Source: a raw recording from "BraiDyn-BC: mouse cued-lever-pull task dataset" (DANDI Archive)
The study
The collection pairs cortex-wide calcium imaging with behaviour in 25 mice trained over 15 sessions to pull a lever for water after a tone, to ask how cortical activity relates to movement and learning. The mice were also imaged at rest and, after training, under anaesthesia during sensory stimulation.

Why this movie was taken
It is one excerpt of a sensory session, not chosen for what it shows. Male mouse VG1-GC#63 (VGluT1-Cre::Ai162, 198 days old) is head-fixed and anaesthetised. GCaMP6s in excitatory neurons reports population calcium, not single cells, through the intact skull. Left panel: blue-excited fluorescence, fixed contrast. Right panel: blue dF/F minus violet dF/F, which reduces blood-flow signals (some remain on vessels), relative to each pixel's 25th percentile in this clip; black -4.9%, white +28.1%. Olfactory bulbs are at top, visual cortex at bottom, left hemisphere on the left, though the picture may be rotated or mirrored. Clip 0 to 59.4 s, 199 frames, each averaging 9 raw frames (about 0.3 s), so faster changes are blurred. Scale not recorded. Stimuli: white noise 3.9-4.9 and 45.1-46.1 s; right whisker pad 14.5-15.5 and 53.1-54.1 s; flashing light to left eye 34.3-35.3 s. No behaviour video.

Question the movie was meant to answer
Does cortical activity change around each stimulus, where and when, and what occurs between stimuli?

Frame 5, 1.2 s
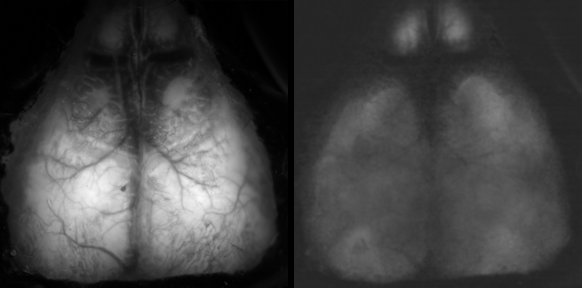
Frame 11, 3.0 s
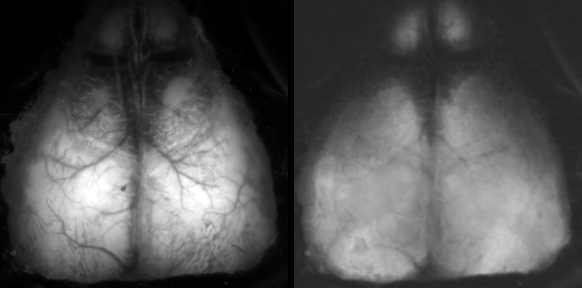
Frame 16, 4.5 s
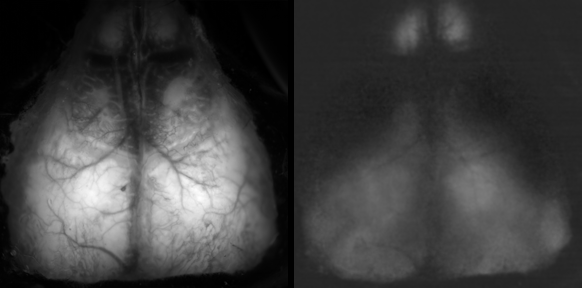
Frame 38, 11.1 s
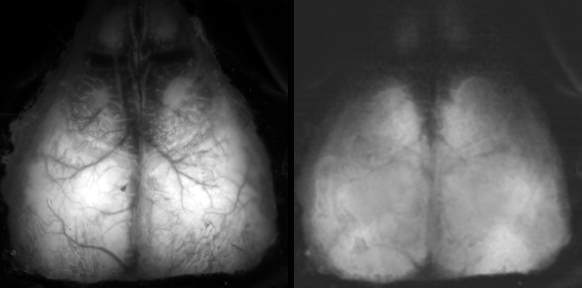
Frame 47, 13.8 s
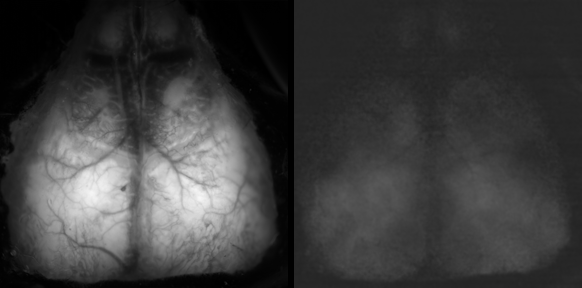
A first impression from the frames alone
Two alternating cortical networks: the frontolateral bands are strongest when medial and posterior cortex is low, and weak at the largest posterior peaks. Seen in frames: the bands stand out at 1.2, 6.6, 18.6, 27.0, 39.0, 42.6 and 59.4 s while medial and posterior cortex is low. At 0.0, 3.3, 11.7, 33.9 and 47.4 s medial frontal and posterior cortex is strong while lateral frontal cortex is weak. Rises against a general fall (6.6, 39.0 s) and from near-silence (18.6, 42.6 s) rule out slow indicator clearance as the only cause. Inference: instead of one cortex-wide up/down rhythm, a medial-posterior network and a lateral sensorimotor network may be weakly coupled oscillators with a phase offset. Established work describes opposed medial and lateral cortical networks in rodents; their link to the ends of individual up states here is the less expected part.

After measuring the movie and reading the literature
Frontolateral cortex sometimes joins anaesthetic slow waves early
In an anaesthetised mouse almost the whole cortex switches on and off together every few seconds, and in 7 of 14 cycles a band at the front and side switched on more than 0.3 s before or after the rest, which can briefly look as if two networks take turns.

The tests that would settle mechanism could not be run: the frames are 0.3 s averages of one minute, without electrodes. What follows is timing and amplitude only.

The first reader saw frames in which two oblique frontolateral bands glow while the rest of an anaesthetised cortex is dark, and inferred two alternating networks. The frames are real; the alternation is not. The bands are symmetrical, well above noise, present in uncorrected blue fluorescence, and remain after deconvolution in 12% of frames.

Yet the band correlates positively with visual cortex (0.55; shift null 0.21), is near antiphase in only 5% of frames, and its mean climbs from 0.0 to 6.6% across visual quintiles. One cortex-wide mode carries 92% of variance. Part of the reader's impression does hold: at three of the six largest band peaks visual cortex is below its median.

What varies is timing. In 14 cycles the band rose more than 0.3 s early in six, late in one and together in seven. The same measure exceeded 0.3 s in 2 of 14 for medial frontal versus posterior cortex and in 0 of 15 between left and right bands. Early starters tended not to end late (Spearman -0.60, p 0.03), also in the same mouse two days later and in mouse GC#48, but not significantly in GC#124 (-0.21, p 0.34), and with the opposite sign in the awake movie of this mouse (0.42, p 0.08). A front-first rule is not supported: the mean lead is 0.20 s here (p 0.07), absent in two movies and reversed in GC#124. Over four anaesthetised movies the count is 16 early, 46 together, 7 late of 69.

Averaging and scaling matter. The display makes a middling band look strong when the rest is dark, nine-frame averaging hides faster order, and a 25th-percentile baseline in a one-minute excerpt fixes relative brightness. None can create opposite slopes in two regions or the same event in the blue-only panel.

The best account is one slow rhythm with cycle-to-cycle variation in frontolateral timing, probably travelling slow waves; propagation is inferred. Against a single wave: band amplitude per cycle is nearly unrelated to visual amplitude (0.19, against 0.89 for medial frontal), band-only re-firing occurs at 6-7 and 39 s, and phase locking to visual cortex fails in GC#124. Two modules locked mostly in phase remain possible.

The passages read of the dataset paper report only evoked maps under anaesthesia. PMC8055070, with PMC10011502 and PMC5401891, already describes mouse slow waves of variable direction. New here are the frontolateral view, this anaesthetic and the band-only re-firing.

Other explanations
(a) Two weakly coupled modules, normally locked in phase: for, independent amplitude, band-only re-firing (6-7, 39 s), changing lead/lag, locking to visual cortex failing in GC#124; against, locking above null in 5 of 6 movies, near-equal peak counts (14 FL, 15 Vis), and bands and posterior-medial cortex bright together in frames 143-146 before lateral parietal cortex. One wave and two in-phase oscillators cannot be separated here; only antiphase alternation is refuted. About 0.2. (b) Clearance, blood-flow subtraction, display scaling or averaging as full cause: against, rises from near-silence, blue-only replication, deconvolution. Scaling and dark surroundings do exaggerate how strong the band looks. About 0.05. (c) Stimulus-driven: 53.1 s coincides with whisker stimulation, but 18.6, 26-27, 39 and 42.6 s follow no consistent stimulus; no stimulus-locked test was possible with five stimuli. About 0.05.

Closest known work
Nearest: PMC8055070 (opened, passages): voltage imaging in anaesthetised mice, 0.5-4 Hz; waves mostly rostral to caudal, direction reversed by local sources and sinks, a few modes dominating. Same: variable direction, few modes, multifocal starts. Differs: voltage, other frequency band, no frontolateral band named. PMC10011502 (opened, passages): mouse wide-field calcium slow waves, a more frequent antero-posterior and a less frequent postero-anterior direction. Same: variable order; differs: single hemisphere, modelling; our front-first bias is not significant. PMC5401891 (opened, passages): barbiturate slow-wave motifs in both directions; it notes that its window missed very lateral and frontal regions. PMC5328594 (opened, passages): spontaneous motifs linked to single neurons; no matching timing test. PMC7835516 (abstract only): focal-onset burst suppression in rats. PMC6608481: not available. Left as new: the bilateral frontolateral band in view, this anaesthetic, and band-only re-firing with amplitude nearly independent of visual cortex.

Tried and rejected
Antiphase alternation: rejected here. Reliable front-first order: not supported (sign-flip p 0.07 here, 0.85 and 0.67 elsewhere, reversed in GC#124). Separate band frequency: spectra of 59 s are too coarse and share peaks at 0.22-0.30 Hz, though the visual signal has more power at 0.08 Hz, which the band lacks. Pure clearance or blood-flow artefact: rejected. Threshold sensitivity: at 0.15 s early/late is 7/3, at 0.45 s 5/0. The control is not perfectly clean: medial frontal vs parietal/visual exceeds 0.3 s in 2 of 14 here. Sign changes in the second component are not evidence of antagonism, because orthogonality to a global mode forces them. The a check threshold is arbitrary. Boxes are fixed in pixels and not atlas-registered, so area names are approximate, more so in other mice. Tests not possible: faster sampling, full session, firing, silencing.

